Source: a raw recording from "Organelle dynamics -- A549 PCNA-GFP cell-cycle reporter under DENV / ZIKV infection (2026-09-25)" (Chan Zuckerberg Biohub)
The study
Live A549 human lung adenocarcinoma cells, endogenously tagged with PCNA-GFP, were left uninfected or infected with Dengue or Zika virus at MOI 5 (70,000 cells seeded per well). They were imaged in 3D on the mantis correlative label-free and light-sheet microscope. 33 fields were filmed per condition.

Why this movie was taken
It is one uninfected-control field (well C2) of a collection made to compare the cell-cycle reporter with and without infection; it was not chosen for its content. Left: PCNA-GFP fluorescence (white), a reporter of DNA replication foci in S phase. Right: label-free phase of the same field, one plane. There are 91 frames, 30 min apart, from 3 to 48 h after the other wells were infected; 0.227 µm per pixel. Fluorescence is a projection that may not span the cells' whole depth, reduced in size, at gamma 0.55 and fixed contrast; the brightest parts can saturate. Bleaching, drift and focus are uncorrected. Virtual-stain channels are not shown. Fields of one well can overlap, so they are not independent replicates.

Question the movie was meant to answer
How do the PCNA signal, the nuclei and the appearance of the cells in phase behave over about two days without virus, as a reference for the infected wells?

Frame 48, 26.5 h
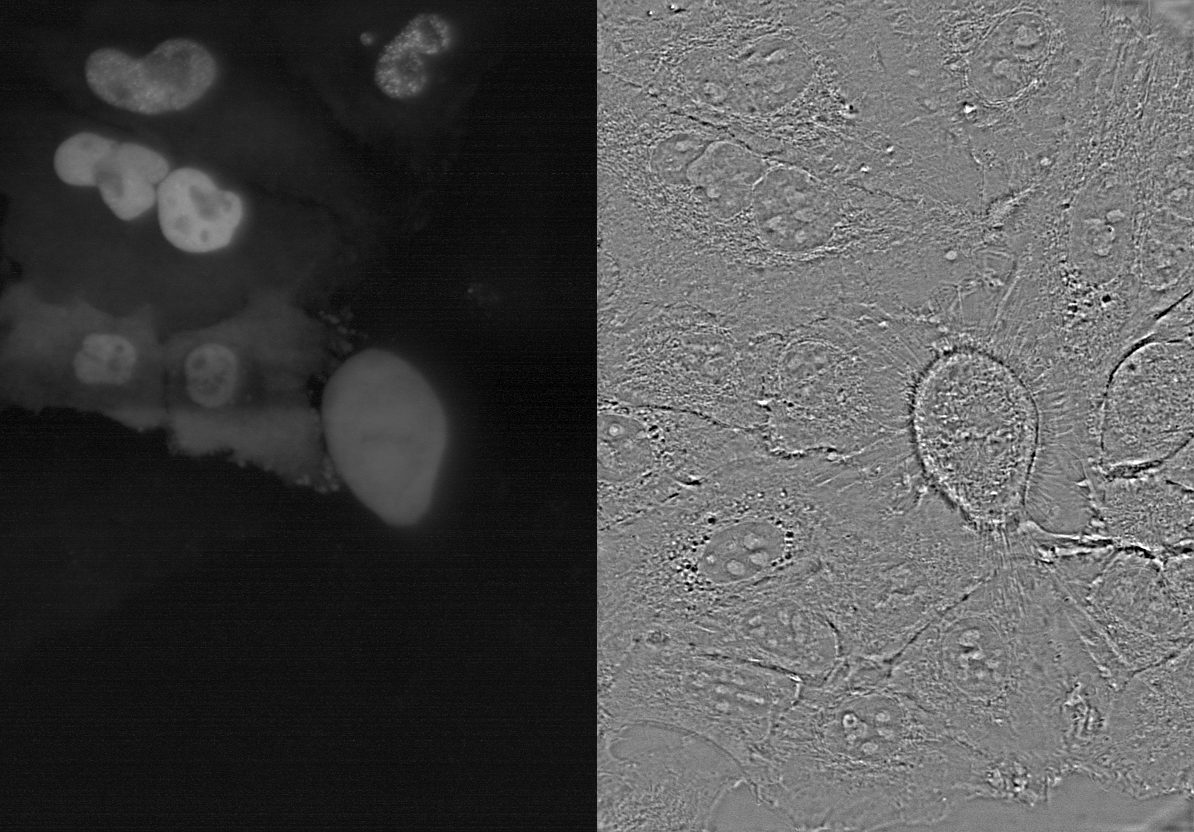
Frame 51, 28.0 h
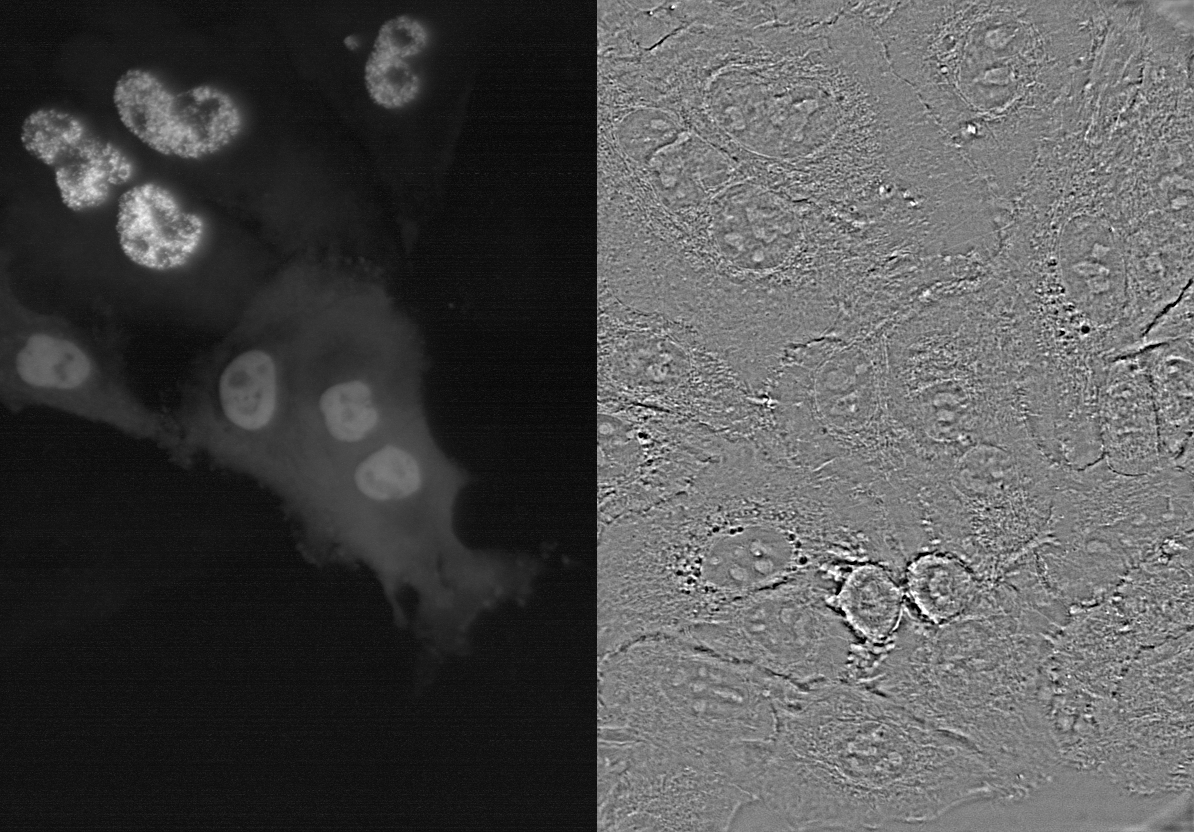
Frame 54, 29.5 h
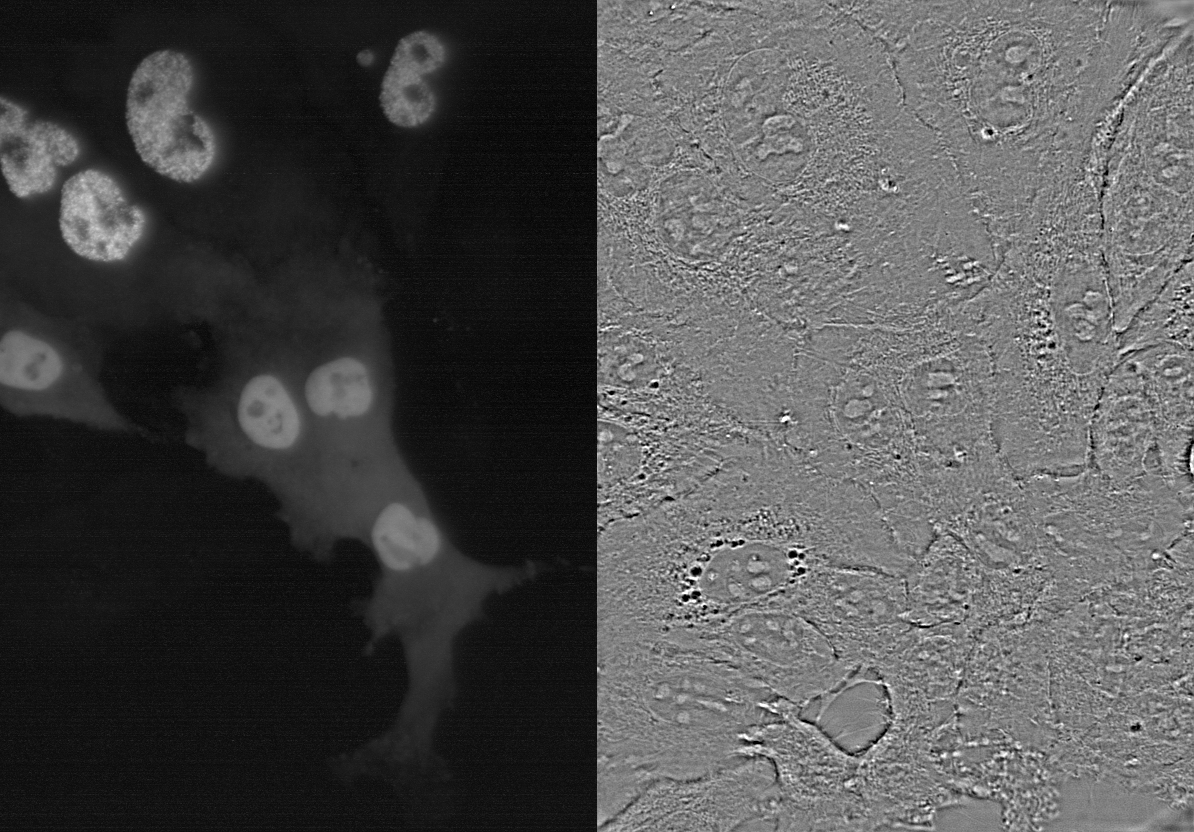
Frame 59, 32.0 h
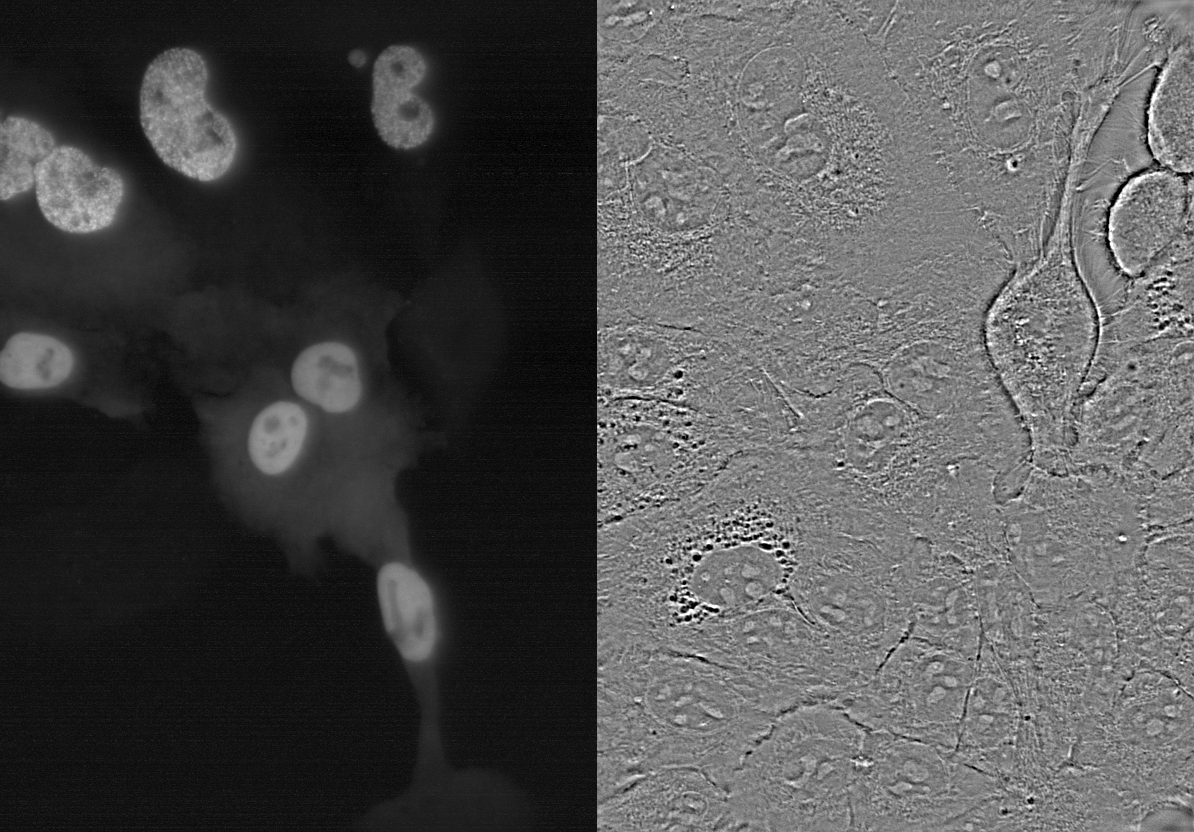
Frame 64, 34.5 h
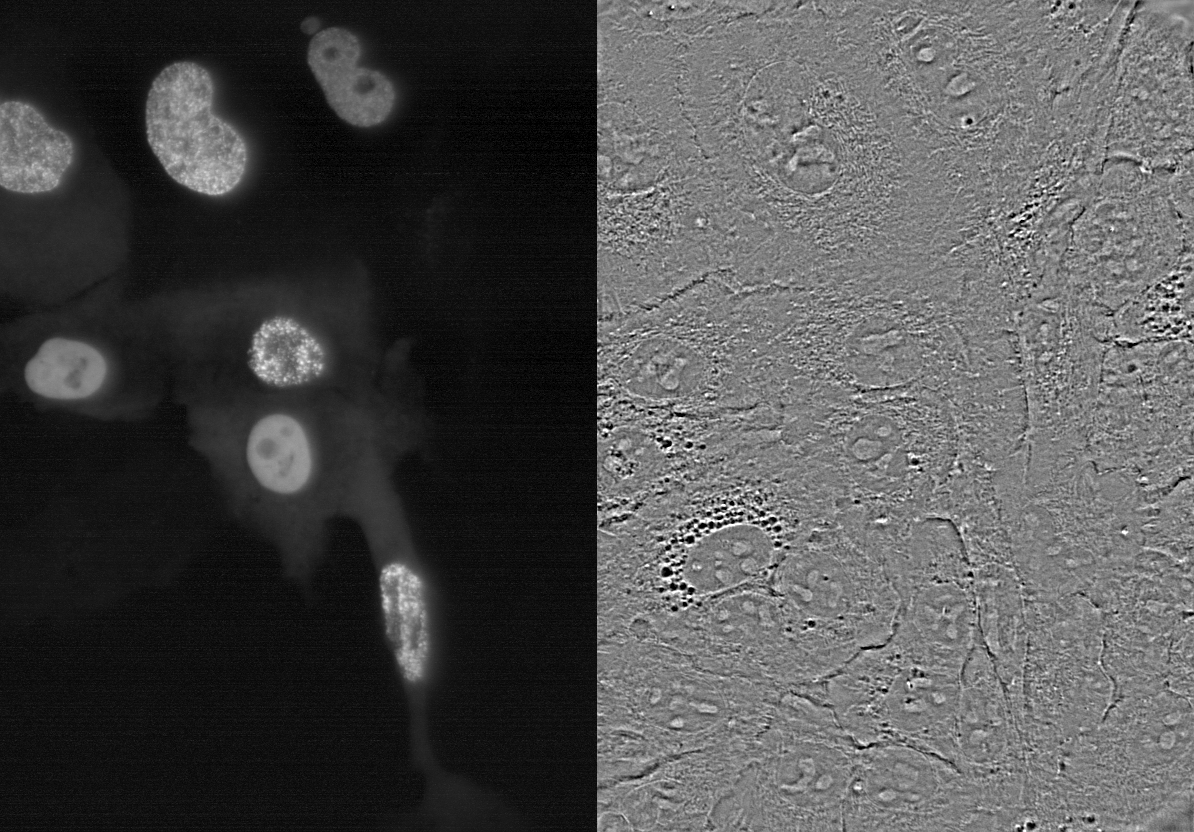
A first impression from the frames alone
Bean-shaped nucleus stays in S phase for over 21 h, with a strongly stretched late-S stage. Seen: foci appear at 26.5 h and are still present at 48 h, against 12-13 h for the central parents and about 14 h for the elongated daughter. From about 44 h large foci stand on a high diffuse background for at least 4 h, whereas the large top cell cleared its foci in about 1 h and the central cells went from large foci to smooth in about 1.5-2 h. A bright rim block near the indentation is visible from about 41.5 to 46 h. Inference: a free PCNA pool is already high while specific, probably heterochromatic, domains remain unfinished, as might follow extra chromosomes or limiting replication factors. Its sister nucleus behaves in the opposite way, so one mitosis gave divergent replication fates.

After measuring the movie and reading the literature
One large nucleus copies DNA unusually long
After one cell split abnormally into at least three, a single large bean-shaped daughter nucleus still showed DNA-copying spots about 22 hours after starting, while 13 fully timed nuclei in the same well took 12.5 to 15.5 hours.

What is missing comes first. This is one nucleus, its S phase had not ended when filming stopped, and without DNA stain, EdU or 3D stacks the cause is untested.

A very large A549 cell rounds up at about frame 35 and divides into at least three cells. One daughter carries a large bean-shaped nucleus. Its PCNA is smooth until frame 47 and breaks into replication foci at frames 48-49. At frame 91 it still has bright foci: at least 21.5 h.

All 13 fully bracketed S phases, from three uninfected fields, took 12.5-15.5 h, whichever of four thresholds is used. The longest unbracketed cases were 16 and 16.5 h. The bean reached the large-focus stage about 18 h after entry, others after roughly 11-14.5 h, so the whole S phase is stretched.

The late stage also looks different, with less certainty. In 22 of 24 other nuclei the space between large foci darkens shortly before the end; in the bean it stays flat. Flat floor with large bright foci holds in 11 of its last 12 frames, and in at most 5 of 12 in 23 others. Against this, two nuclei of one multinucleate cell also lack the dip; the bean's floor was just starting to fall at the last frame; a first version of the test failed; and its diffuse level is not higher than that of some neighbours. Projection through a thick nucleus could produce the flatness. It could not produce the duration, and neighbours in the same frames look normal.

Size is not settled. Among the 13 timed nuclei size does not predict duration, but all are smaller than the bean. The comparably large parent had an ordinary late stage, but it was already replicating at the first frame, so its duration is unknown.

Of the other multipolar daughters, the small sister starts foci in the same half hour and fades without a late stage; the lobed one left the field while still in S. Divergence between two sisters is seen; unequal DNA is inferred.

Multipolar divisions are known to share DNA unequally, and newly aneuploid RPE-1 cells filmed with PCNA-GFP are known to have a longer first S phase. Tetraploid cells do not scale PCNA foci and factors, but lengthen early S. The long S phase is thus a strong, spontaneous case of a known effect. What remains new is the size of the delay and the flat-floored late stage, in one unfinished nucleus. The record has no paper. Measuring every large and multipolar-derived nucleus in the 33 control stacks, in 3D, would decide whether it is more.

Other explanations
1. Ordinary scaling with nuclear size or DNA content, about 20%. For: the bean is very large (about 11,600 px), outside the range of the 13 timed nuclei (up to about 7,700 px). Against: within that range size does not predict duration (Spearman -0.26, p = 0.39), and the equally large parent had a normal dark-floored late stage, cleared in 1-2 frames. Not excluded: the parent's S phase is left-censored (at least 14 h), so no very large nucleus gives a full duration.

2. Replication arrest, damage, or PCNA retained on finished DNA, about 10%. For: persistent foci on a flat pool. Against: the pattern keeps progressing and foci grow. No marker decides.

3. Projection haze through a thick or folded nucleus, about 10%, for the flat floor only. It could create the flatness but not the duration. Needs 3D data.

4. Tracking swap, focus, bleaching, clipping or display scaling for the duration, below 2%: identity was checked frame by frame and neighbours look normal.

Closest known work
NEAREST: PMC10008630 (opened). Same: PCNA-GFP live imaging in RPE-1, S length from foci appearance to disappearance in the first S phase after mis-segregation; aneuploid cells are longer (mean 662 vs 540; read as minutes), with replication stress. Differs: drug-induced mis-segregation, about 1.2-fold, versus a spontaneous multipolar division in A549 and at least 1.5-fold. Left as new: only the size of the delay and the flat-floored late stage, in one nucleus.

PMC8986533 (opened). Same: PCNA imaging of the first S phase after genome doubling; fewer foci than DNA content predicts; insufficient replication factors. Differs: tetraploids; early S is the part lengthened.

PMC2289843 (opened). Same: multipolar mitoses give daughters with highly unequal DNA (18-46% of the total in tripolar divisions). Differs: no later S-phase timing in the passages read.

PMC3447815 (opened). Baseline PCNA patterns, HeLa S phase 7.2 h; hydroxyurea at least doubles S but holds an early-like pattern, unlike the bean.

PMC11311332 (opened). PCNA rises through S and plateaus in G2; HeLa S phase 7 h.

PMC5464964 (opened). Endogenous PCNA reporter; no such case in the passages read.

PMC13325660 (not opened; abstract only). Spontaneous multipolar mitosis yields viable progeny with variable chromosomes.

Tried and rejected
- Global-threshold segmentation merged cytoplasm with nuclei; replaced by local threshold, watershed and tracking.
- A circular-mask test for 'flat floor plus bright foci' did not separate the bean: it flagged mid-S frames elsewhere and only frame 86 of the bean. The segmented profile replaced it; that choice was made after seeing the data.
- 'The diffuse background is unusually high' was rejected in absolute terms.
- 'The flat-floored stage lasts one frame in all others' was narrowed: by measurement up to 5 of the last 12 frames.
- Size predicting duration: no correlation among 13 timed nuclei, but none is as large as the bean.

